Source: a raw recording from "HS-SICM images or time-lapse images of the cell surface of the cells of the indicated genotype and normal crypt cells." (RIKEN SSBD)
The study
The authors use high-speed scanning ion conductance microscopy (HS-SICM) to map the surface of living cells from normal mouse intestinal crypt organoids, mouse intestinal tumour organoids with different driver mutations, and human colon cancer organoid lines with or without TGF-β.

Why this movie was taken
It is the single recording for genotype A (ApcΔ716 alone), one of a set covering several genotypes and normal crypt cells. No stimulus is recorded. A glass nanopipette measures height point by point, without contact or labels. The view is top-down onto the surface, inferred to be apical; colour is relative height, by usual convention dark brown low through gold to white high, with no colour bar. There are 23 frames, listed as 18.3 s apart (0 to 403 s), with no printed clock. Lateral scale is unknown; the field is probably a membrane patch some micrometres wide, apparently 50 x 50 scan points interpolated to 400 x 400 pixels. One contrast stretch is shared by the mouse movies, but whether the authors used one height scale is unknown. Frames appear individually levelled, so overall rise or fall is hidden, and are not aligned, so whole-pattern shifts may be drift. Straight vertical streaks or steps and single-point specks are probably artefacts.

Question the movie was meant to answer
What is the surface relief of living ApcΔ716 cells, and does it change over minutes?

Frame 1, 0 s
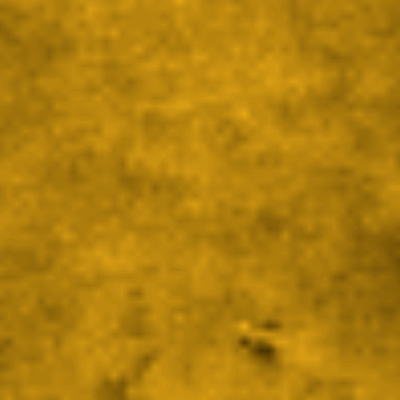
This patch of living tumour epithelium, probably apical, carries only ApcΔ716, a truncation that in other work stabilises β-catenin and keeps Wnt target genes on, enough to start adenomas. In intestinal epithelia generally, the apical membrane lies over an actin cortex. Bundled actin raises microvilli or ruffles, ezrin-type linkers tie membrane to cortex, and endocytosis and exocytosis remove and add membrane. Surface relief therefore reports the balance between cortical support, actin-driven protrusion and membrane traffic, and repeated mapping over minutes tests whether that balance is steady or shifting.

At the start, the cortex appears to hold most of the membrane in a fairly even sheet, with shallow mottling and no tall ridges or clear array of microvilli. The mottling is close to the scan-point size, so short or crowded microvilli could go unresolved. The strongest relief is a cluster of small depressions beside a raised spot, where the membrane dips sharply over a few scan points. It could be an invagination, a gap between low folds or a site of membrane turnover; a single scan cannot separate these from a brief height error. A broader low flank and a shallow hollow at another margin probably reflect gentle cell curvature or folds, though neither is clearly a cell junction.

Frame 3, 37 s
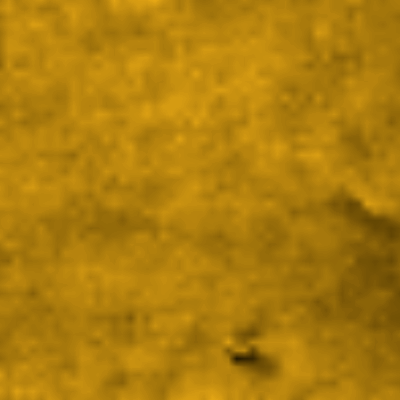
The membrane depression persists through three scans, so it is probably a real surface structure rather than a brief height error, which weakens that reading from my first note. Its two low pockets stay separated by a narrow ridge while their outline changes. A lifetime of at least 37 s fits a gap between small folds or a stable invagination; a single clathrin-coated pit would usually be smaller, though without a scale I cannot exclude endocytosis. Its slight sideways shift may be drift.

The clearer change is at the low flank, where the border with the adjacent raised membrane was gradual through 18 s but forms a sharp oblique step by 37 s, more than twice as steep. The pit's shift is too small to explain this fully, so the cortex may be lifting a fold or ruffle there by actin assembly, or the lower side may be sinking; levelling hides which. A cell margin coming into view is also possible. Meanwhile the other marginal hollow has become shallower. Most of the sheet stays even apart from a broad, gentle central rise, clearest at 18 s, which is probably slow curvature of the cell surface or its cortex rather than a fold.

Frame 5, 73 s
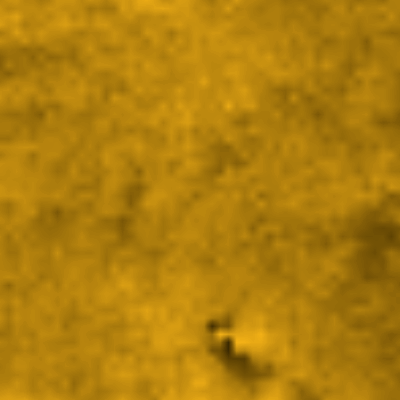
The membrane around the depression is being remodelled: the compact pair of pockets opens into an oblique groove by 55 s, and by 73 s the membrane along one side has risen into a small, smooth swelling. The narrow ridge between the pockets now joins that swelling. A groove growing along a rising lip fits a gap beside a fold better than a single round endocytic pit. Branched actin assembly probably pushes the fold up, though local detachment of membrane from cortex could also raise it. A macropinocytic cup would start similarly, but no closure is visible.

At the low flank, the sharp step and its raised crest last through 55 s, then flatten by 73 s. The groove's small shift would not carry the step out of view, so drift alone does not explain its loss. A lifetime of tens of seconds favours a transient ruffle and weakens my cell-margin reading. The rest of the sheet shows only faint, shifting hollows, so the clearest remodelling is local.

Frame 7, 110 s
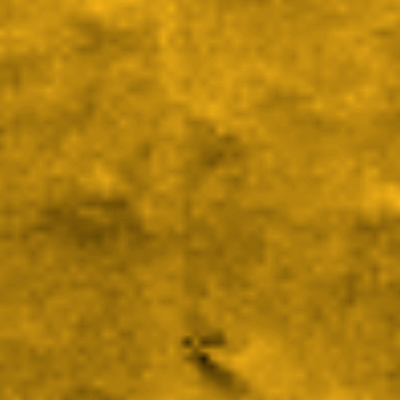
The fold beside the groove is broadening and losing its sharp crest: the compact swelling at 73 s becomes a lower, wider rise by 110 s. Its actin support is probably being redistributed; a small bleb spreading as cortex reforms beneath it would look similar. The groove stays open, and the upper pocket lengthens into a slot separated from it by the narrow ridge. With no closure after nearly two minutes, a macropinocytic cup is less likely and a standing cleft between folds more so.

The groove also shifts by several scan points while a shallow central hollow stays nearly in place, so uniform drift alone may not explain it; the fold itself may be migrating.

Elsewhere, a faint hollow at 73 s becomes more distinct by 92 s and widens into a basin by 110 s, perhaps through local cortical contraction. The low flank becomes shallower, with a raised patch beside it at 110 s, so the wider sheet is remodelling more than my last note suggested.

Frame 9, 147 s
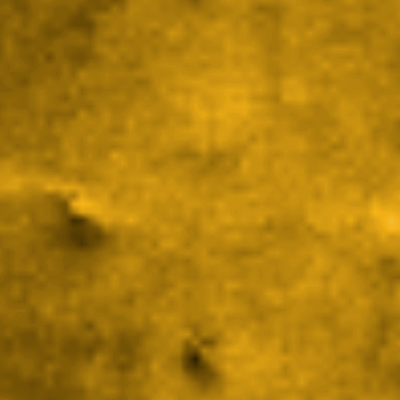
The membrane builds a second pit-and-fold pair, this time at the basin. The basin first gathers into a compact pit at 128 s. By 147 s the pit is deeper and a sharp curved ridge bounds one side, extending from the small rise already beside the basin. The older groove stays almost in place, so drift is unlikely to explain this, and levelling should not create so abrupt an edge. Contraction alone, my earlier suggestion, now seems incomplete: actin assembly probably raises the ridge while the adjoining membrane sinks or is left low. A local endocytic invagination remains possible, but nothing closes over it.

The older groove retracts meanwhile: its slot shrinks to a remnant, and its long arm shortens into an oval pit as the neighbouring fold stays low and broad. The cortex probably relaxes there, or membrane is redistributed. Both marginal areas flanking the new ridge also look lower, which could be gentle bending or levelling.

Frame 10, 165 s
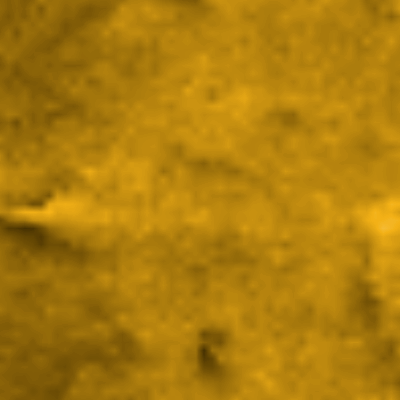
The new fold is moving and changing shape within a single scan interval, which fits a mobile ruffle better than a fixed pit rim. Near the field margin its crest has advanced toward the low side, and membrane behind it has dropped into a small notch, so the curved ridge is now a narrow tongue with low membrane on both sides. Raised membrane partly occupies the former pit's place, and the deepest point now lies nearer the margin, in an oblique trough. The older groove shifts slightly the opposite way, so uniform drift cannot explain this. Actin is probably assembling along the advancing edge while support is lost behind; movement during the scan may sharpen the tongue. Nothing closes over the trough, so engulfment is not shown.

The older groove persists, but its slot remnant widens again, so its retraction was not steady. At the opposite margin, raised membrane extends beside a deepening hollow, perhaps another fold forming.

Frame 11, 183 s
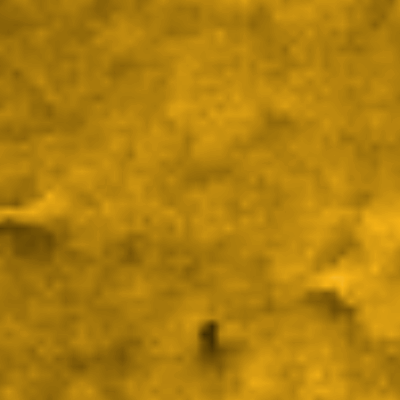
The raised membrane I suspected of forming a third fold at the opposite margin has now advanced inward as a pointed tongue. Within one scan interval it covers the hollow that lay beside it at 165 s, and low membrane now flanks it as a sharp trough on one side and a shallower notch on the other. The older groove and the second fold barely shift, so drift cannot explain this advance. Branched actin assembly probably drives the front. The low flanks could be membrane drawn into the tongue or simply left behind; a bleb is less likely to make so angular a tip.

The second fold is meanwhile retreating: its raised body shrinks toward the margin and the trough below becomes a broader hollow, perhaps as actin support is lost. In the older groove, the ridge between the pockets is no longer resolved and they read as one compact slot, deepest where the upper pocket was. It remains open after three minutes, which still favours a standing cleft over an engulfing cup.

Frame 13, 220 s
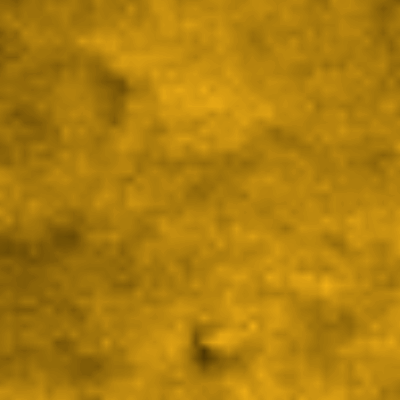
The two marginal folds lose their steep relief while a new edge forms elsewhere, so this cortex seems to hold a sharp fold only briefly. The third fold's pointed tongue rounds into a compact swelling by 202 s and is only a faint rise by 220 s, its sharp trough softening with it. Actin disassembly probably lets that membrane settle back; no cup closes, so uptake is not shown. The second fold's crest is already gone by 202 s, leaving a broad low area. Its fate is less clear: the hollow beside it has shifted about 12 scan points toward the margin since 73 s, roughly a quarter of the field, so the fold may have travelled partly out of view instead of collapsing in place.

Across the sheet, faint dips at 202 s become an oblique hollow by 220 s that cuts into one flank of the broad central rise. The rise itself is not new, having been present in varying strength since the first minute; the change is its flank, now about twice as steep as anything on that part of the surface one scan earlier. A fourth fold may be sharpening from this standing rise, though one scan cannot show whether it will last.

The older groove persists, but a small lip now pushes against its side, bending the slot into an elbow. Its longer life suggests a more stable cleft that nearby protrusion keeps reshaping.

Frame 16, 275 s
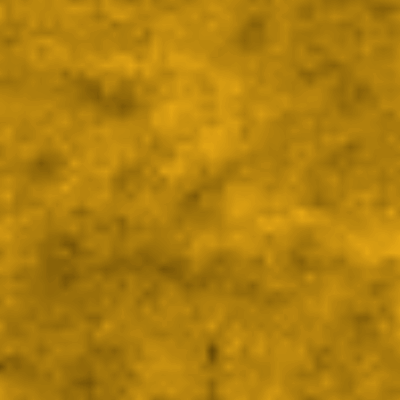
The long-lived groove is now narrowing toward closure. The lip that bent it fades by 238 s, the elbow straightens into a slim slot by 256 s, and by 275 s only a small pit remains, not much more than half as deep as the slot one scan before. The cleft I called stable is therefore finite, lasting over four minutes. Its flanks may be coming together as cortical support changes, or its floor may be rising; a very narrow cleft could also look shallower than it is to the pipette. Sealing and membrane uptake are not shown.

The fourth fold's edge on the central rise does last. The rise gains a clearer border with a short trough below at 238 s, while the hollow beside it becomes a slot by 256 s. By 275 s its slopes have softened and its top is slightly lower and patchier, probably as actin support redistributes, although the hollow and trough remain. The steep phase thus lasts about three scans, much like the marginal folds, while the gentle rise beneath outlives it.

Beyond that trough, a raised band beside a broad low zone is distinct at 275 s. It could be another fold, but levelling and a single scan leave this uncertain.

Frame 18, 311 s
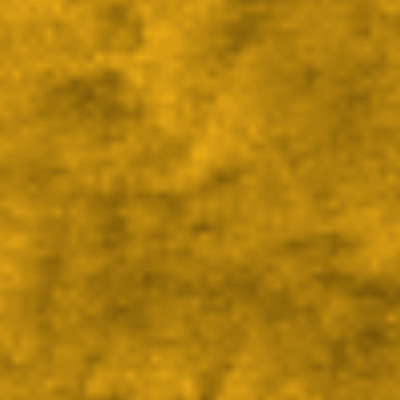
The central rise changes outline without growing taller. Its patches join at 293 s, and by 311 s they form an uneven ridge reaching the field margin, with a trough still under its inner edge, while its height above the sheet stays about as at 275 s, slightly below its level at 238 s. The hollow on one flank broadens while the one nearer the margin deepens, then spreads obliquely. The fourth fold is therefore being redistributed along a longer line, perhaps by renewed actin assembly at some points, or by membrane moving between them; a stronger protrusion is not shown. Its edges are also gentler than those of the marginal folds, so slow bending of the cortex fits as well as ruffling.

The raised band beyond the trough is short-lived: it softens at 293 s and by 311 s survives mainly near one margin, where narrow slots now cut its lower side. Its neighbouring low zone breaks into scattered hollows, probably as cortical support shifts; scan noise may exaggerate the smallest ones.

The old groove is still a compact pit at 293 s, but only a shallow notch between raised flanks at 311 s. It has also shifted toward the field edge, so sealing remains unproven.

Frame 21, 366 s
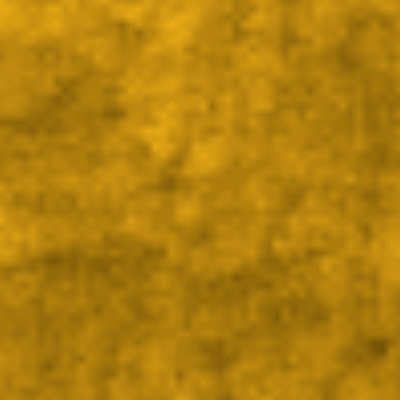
The central rise subsides, so whatever held it up is weakening. From 330 s its height above the surrounding sheet falls to roughly half its 220 s level, about what it was at the start. It loses its sharp crest and the trough under its inner edge by 348 s, as raised membrane spreads past that edge. A small notch then appears in its flank, and by 366 s a short oblique cleft separates two raised lobes at its tip. Actin support has probably become uneven there, letting membrane sink between two better-supported patches; with one clear scan, a brief dip remains possible.

Beyond the rise, the low zone first seen at 275 s persists. Its deepest part takes an elbow shape at 330 s, then spreads evenly by 348 s without a clear change in overall depth. Its border with the raised membrane is still present at 366 s, perhaps marking differing cortical tension, or gentle bending.

The old groove survives at most as a faint furrow at the field edge, whereas a separate pit near a field corner lasts throughout. The furrow fits flattening or movement out of view as well as closure, so closure is still unproven.

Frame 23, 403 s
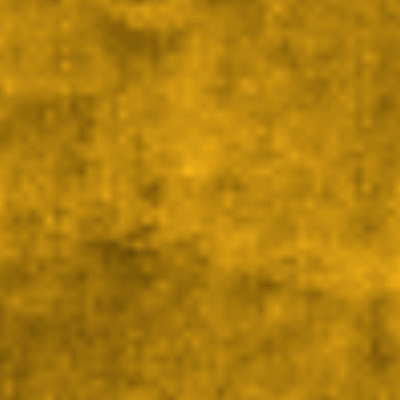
The central rise weakens once more and then recovers modestly. At 385 s it stands less above the sheet than in any other scan, with raised membrane scattered toward the near margin, and the cleft between its lobes is mostly gone. By 403 s its tip is one broad rise, of about the height seen at the start. The pit at the cleft's base keeps nearly the same depth in all three scans, so the split was more than a brief height error. Cortical support may have become more even, or membrane has spread across the gap; engulfment is not shown.

Near the margin, the membrane forms another hollow-and-ridge pair: a slot opens beneath a raised patch at 385 s and widens into a basin by 403 s. The lasting corner pit barely moves, so drift is unlikely to explain this. Beyond the rise, the low zone deepens on one side while membrane on the other looks higher, which could be cortical rearrangement, bending or levelling.

Over nearly seven minutes, this ApcΔ716 surface repeatedly builds and loses local relief without a recorded stimulus. Actin turnover is the likeliest driver, but this recording alone cannot attribute it to the Apc mutation.

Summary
This ApcΔ716 tumour-cell surface is a membrane sheet, probably apical, whose relief reflects cortical support, actin-driven protrusion and membrane traffic. It begins fairly even at 0 s, with one cluster of small depressions and a broad, gentle central rise. By 73 s the depressions have become a groove beside a swelling; the groove is shorter by 147 s, a compact slot at 183 s and a small pit at 275 s, and after 293 s only a shallow notch or faint furrow remains at the field edge. A step at the low flank appears by 37 s and flattens by 73 s. Two more marginal folds sharpen between 147 and 183 s, change shape within single scan intervals, and are gone or faint by 220 s, one of them perhaps by moving out of view. The central rise sharpens on its flank between 220 and 256 s, giving a fourth fold, changes outline to 311 s, then subsides to about its starting height from 330 s, splits at its tip at 366 s and is one broad rise at 403 s, bordered by a low zone that lasts from 275 s. Local actin assembly and loss probably drive these cycles, but no molecule was imaged and no membrane uptake was shown.

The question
The movie answers this partly. The surface is mostly a low, mottled sheet interrupted by pits, grooves and transient folds, with no clear microvillar array, although scan spacing could hide one. It does change over minutes: compare the even sheet at 0 s, the groove at 110 s, the two sharp marginal folds at 183 s, their absence at 275 s, and the low zone at 403 s. Local features change while others nearly hold position, so drift and levelling cannot explain everything. Against the companion recordings, shown with the same contrast stretch, this patch is the flattest: its displayed relief is about 0.4 times that of normal crypt cells, and the three multi-mutant lines are also rougher. The normal crypt surface remodels too, so changing relief is not special to ApcΔ716. With one recording per genotype, an unknown field size and possibly different height scales, the flatness cannot be assigned to the mutation. Real heights, widths and net rise or fall remain unknown.

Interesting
1. Relief has different lifetimes. Steep edges, at the margins and on the central rise, last roughly two to four scans, about a minute or less, whereas the groove stays a distinct pit for nearly five minutes and the gentle central rise recurs throughout. This may reflect fast actin protrusion on a slower cortex. I am fairly confident of the difference, but not its cause. Dorsal ruffles mapped by SICM on osteoblasts are about 1 µm wide and 100-300 nm high (PMC7961864), so a calibrated field would test the comparison. Pairing HS-SICM with live F-actin and ezrin imaging, then inhibiting Arp2/3 or formins, would test the cause.

2. Raised membrane repeatedly forms beside low membrane (147, 183 and 403 s). Folds may draw membrane from their flanks, or local contraction may couple the two. I am moderately confident of the pairing; levelling could exaggerate broad lows. Calibrated heights with a membrane label, and separate myosin II inhibition, would help separate these.

3. The groove narrows, loses nearly half its depth between 256 and 275 s, and then fades at the field edge. It could have flattened, sealed, become too narrow for the pipette or moved away. Its life is longer than the 30-130 s of macropinocytic cups in Dictyostelium (PMC7614961), though mammalian cups may differ. My confidence in closure is low. Fluid-phase dextran uptake with dynamin and macropinocytosis inhibitors, plus faster, finer scans over a larger field, would distinguish these.

